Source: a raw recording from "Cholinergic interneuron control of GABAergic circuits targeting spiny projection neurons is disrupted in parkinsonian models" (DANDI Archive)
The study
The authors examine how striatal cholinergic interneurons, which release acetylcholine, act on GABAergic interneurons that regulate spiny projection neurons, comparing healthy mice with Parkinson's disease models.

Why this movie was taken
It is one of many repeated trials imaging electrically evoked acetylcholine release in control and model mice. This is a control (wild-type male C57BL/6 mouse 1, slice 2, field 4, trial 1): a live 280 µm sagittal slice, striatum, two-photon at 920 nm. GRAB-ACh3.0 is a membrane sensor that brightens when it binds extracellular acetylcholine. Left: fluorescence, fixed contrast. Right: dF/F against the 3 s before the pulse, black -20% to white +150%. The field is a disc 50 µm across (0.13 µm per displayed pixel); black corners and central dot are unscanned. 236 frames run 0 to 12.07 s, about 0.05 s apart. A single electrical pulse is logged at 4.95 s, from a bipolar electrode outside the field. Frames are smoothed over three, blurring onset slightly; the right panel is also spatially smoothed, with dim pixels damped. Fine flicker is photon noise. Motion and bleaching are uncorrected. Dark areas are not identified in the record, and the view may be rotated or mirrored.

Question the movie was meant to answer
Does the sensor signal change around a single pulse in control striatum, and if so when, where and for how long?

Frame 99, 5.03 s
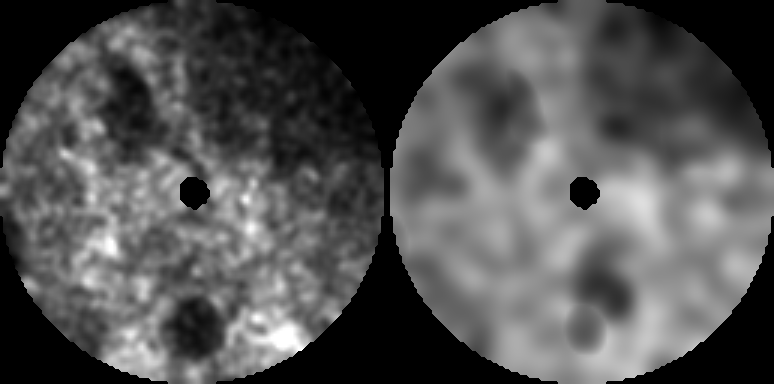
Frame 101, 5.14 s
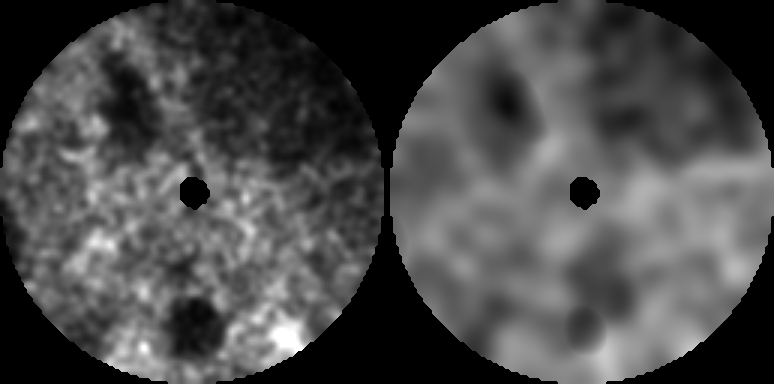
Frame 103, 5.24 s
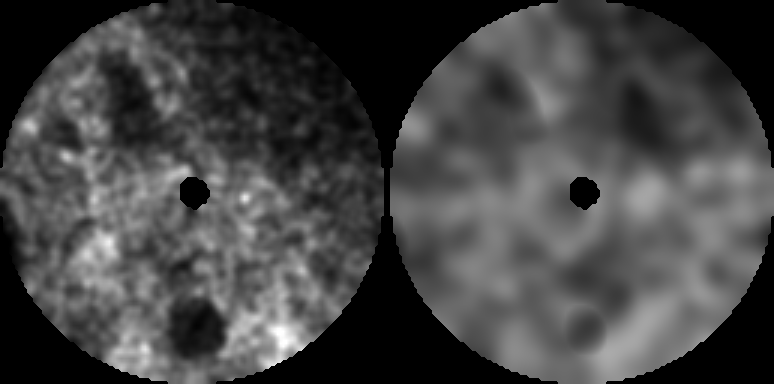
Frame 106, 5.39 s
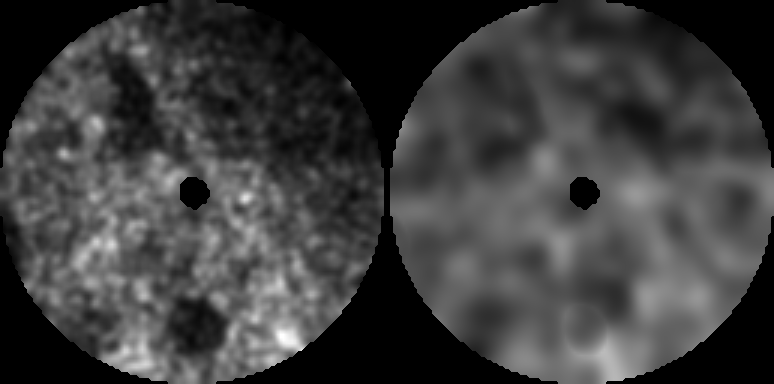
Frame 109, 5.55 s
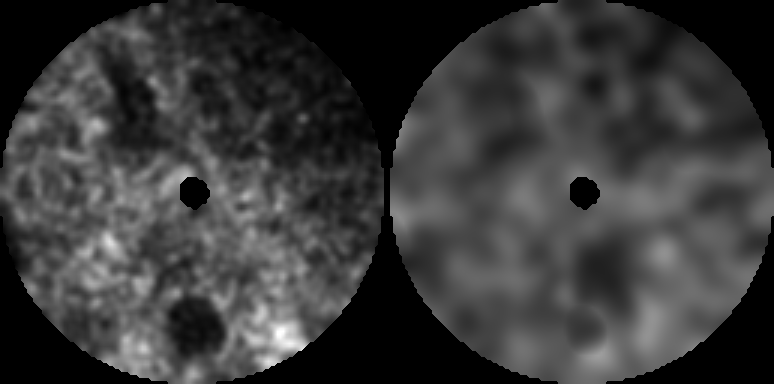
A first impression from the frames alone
Evoked acetylcholine signal falls in three phases: quick, slow, then quicker again. Seen: median dF/F goes from about 58% at 5.14 s to 49% at 5.24 s, 40% at 5.39 s, 34% at 5.55 s, 28% at 5.70 s, 20% at 5.86 s and 12% at 6.01 s, so the proportional loss is slowest near 5.5 s and then speeds up. Established: first-order unbinding at one fixed rate, or a sum of decaying exponentials, does not accelerate in proportion. Inference: free acetylcholine is held up for a few hundred milliseconds, by asynchronous or recruited release that then stops, or by acetylcholinesterase that is temporarily saturated and then catches up. Sensor saturation could explain a flat top but is less likely near 35%. A slow baseline offset or slight focus drift could also bend the tail.

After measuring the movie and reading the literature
One slow, bent acetylcholine decay; three phases unproven
In one of six recordings, acetylcholine released by a single pulse faded unusually slowly and not as a simple exponential, but the claimed late speeding-up is within what noise can produce and its cause is untested.

The decisive test, averaging repeated trials of this field, could not be run, and the claimed late acceleration failed a fair noise test. When its position and width are left free, smooth decays plus this movie's noise accelerate as much in 68% of simulations. With windows chosen after seeing the trace, the figure is about 9%.

What is seen is this. One pulse raised GRAB-ACh3.0 fluorescence in the labelled field by about 69%, and the first reader's values for the fall are correct. Fractional loss slows from 1.8 to 1.06 per second near 5.5 s, then measures 2.1 before being lost in noise. The slow middle is firm; the third phase is not. It is weak or absent in the bottom, right and outer parts of the field, although every random split shows it.

Two features are better supported, each in 1 of 6 movies. Half-decay takes 0.51 s, against 0.14-0.21 s in the other five, including the neighbouring field of the same slice. And two exponentials ending within 2% of baseline do not fit; an offset of -5% would rescue them, but the trace near zero by 7 s speaks against it.

None of the other five shows a shoulder. Injecting this decay into their noise shows that the absence is informative in two, and that the three weak responses could have hidden it.

Processing is an unlikely source. The three-frame smoothing leaves exponential rates unchanged, display saturation and sideways shift are tiny, and averaging regions with different exponential rates cannot cause acceleration. Axial drift and slow brightness changes remain possible, and a single excerpted trial cannot exclude them.

The mechanism is untested. Release lasting until about 5.67 s and a saturating process with a quick initial component fit equally. Continuing release is inferred only if the neighbouring field's clearance applies; with slower clearance most of it vanishes. Mouse 3's larger but faster response argues against amplitude alone saturating clearance. An unlogged 20 Hz train, which this laboratory has used, fits worse and contradicts the record.

The source paper averages three trials, compares amplitude and says signals return within a few seconds; Fig. 7b could not be viewed. The nearest paper opened reports slower single-pulse decay when acetylcholinesterase is inhibited. All that remains new is an unexplained slow, bent decay in one trial.

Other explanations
1. Prolonged or recruited release that stops near 5.6-5.7 s (about 12%). For: release estimated with the neighbouring field's decay rate (3.6 per s) stays at 0.91-1.21 from 5.14 to 5.55 s, then falls to 0.25 by 5.86 s, baseline SD 0.13; release ending at 5.67 s fits (rms 0.0102). Against: it assumes the neighbour's clearance; with 2 per s, estimated release after 5.1 s is at most 0.43. No blocker data.

2. Noise, baseline or focus artefact producing most of the departure from an ordinary decay (about 23%). For: free-window p 0.68, offset of -5% rescues exponentials, weak in bottom, right and outer field, single trial. Against: slowness is far beyond noise, all random halves agree, no lateral shift. Axial drift cannot be measured from one plane.

3. Unlogged pulse train or drug (about 5%). For: the laboratory's related study used 20 pulses at 20 Hz and sulpiride. Against: the record says a single pulse; release forced to end at 5.90 s fits worse (0.0158 against 0.0102). Drug state is in a trials table I could not see. Cholinesterase inhibition slows the signal, but none is recorded.

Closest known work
Nearest: PMC13449880 (opened in part). Single-pulse GRAB-ACh3.0 signals in mouse dorsolateral striatal slices, fitted with one-phase decay; acetylcholinesterase inhibition lengthens the half-life and triples the area. Same: sensor, tissue, single pulse, prolonged decay. Differs: drug-induced, treated as single exponential. Left as new: only a bent decay without a recorded drug, in one trial.

PMC11741361 and PMC12674127 (opened in part): similar rig and sensor; control decay within 1-2 s, sulpiride enlarges the signal, 20-pulse trains also used. Differs: amplitude or area, at 32-34 C, no decay-shape analysis in passages read.

PMC13320840 (source, opened in part): as in the source section.

PMC10611775 and PMC7547109 (not opened; search openings only): leads on cholinergic network activity, not tests of this shape.

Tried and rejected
Display saturation and lateral drift as causes: too small. Frame smoothing: 1-2-1 smoothing leaves a single exponential's rate unchanged from 5.03 s on, so it cannot make a shoulder. Averaging over the field: positive mixtures of exponentials cannot accelerate; but field averaging does hide regional differences. Baseline choice: little effect. Stray light: raw rise in the dim upper-right area was only about 3 grey levels. A train ending at 5.90 s: poorer fit. Three-phase claim by free-window test: not supported. The first reader set sensor saturation aside because the signal was near 35%; that is unsafe, since a saturating model with a fitted ceiling of about 67% plus a fast term fits to noise.

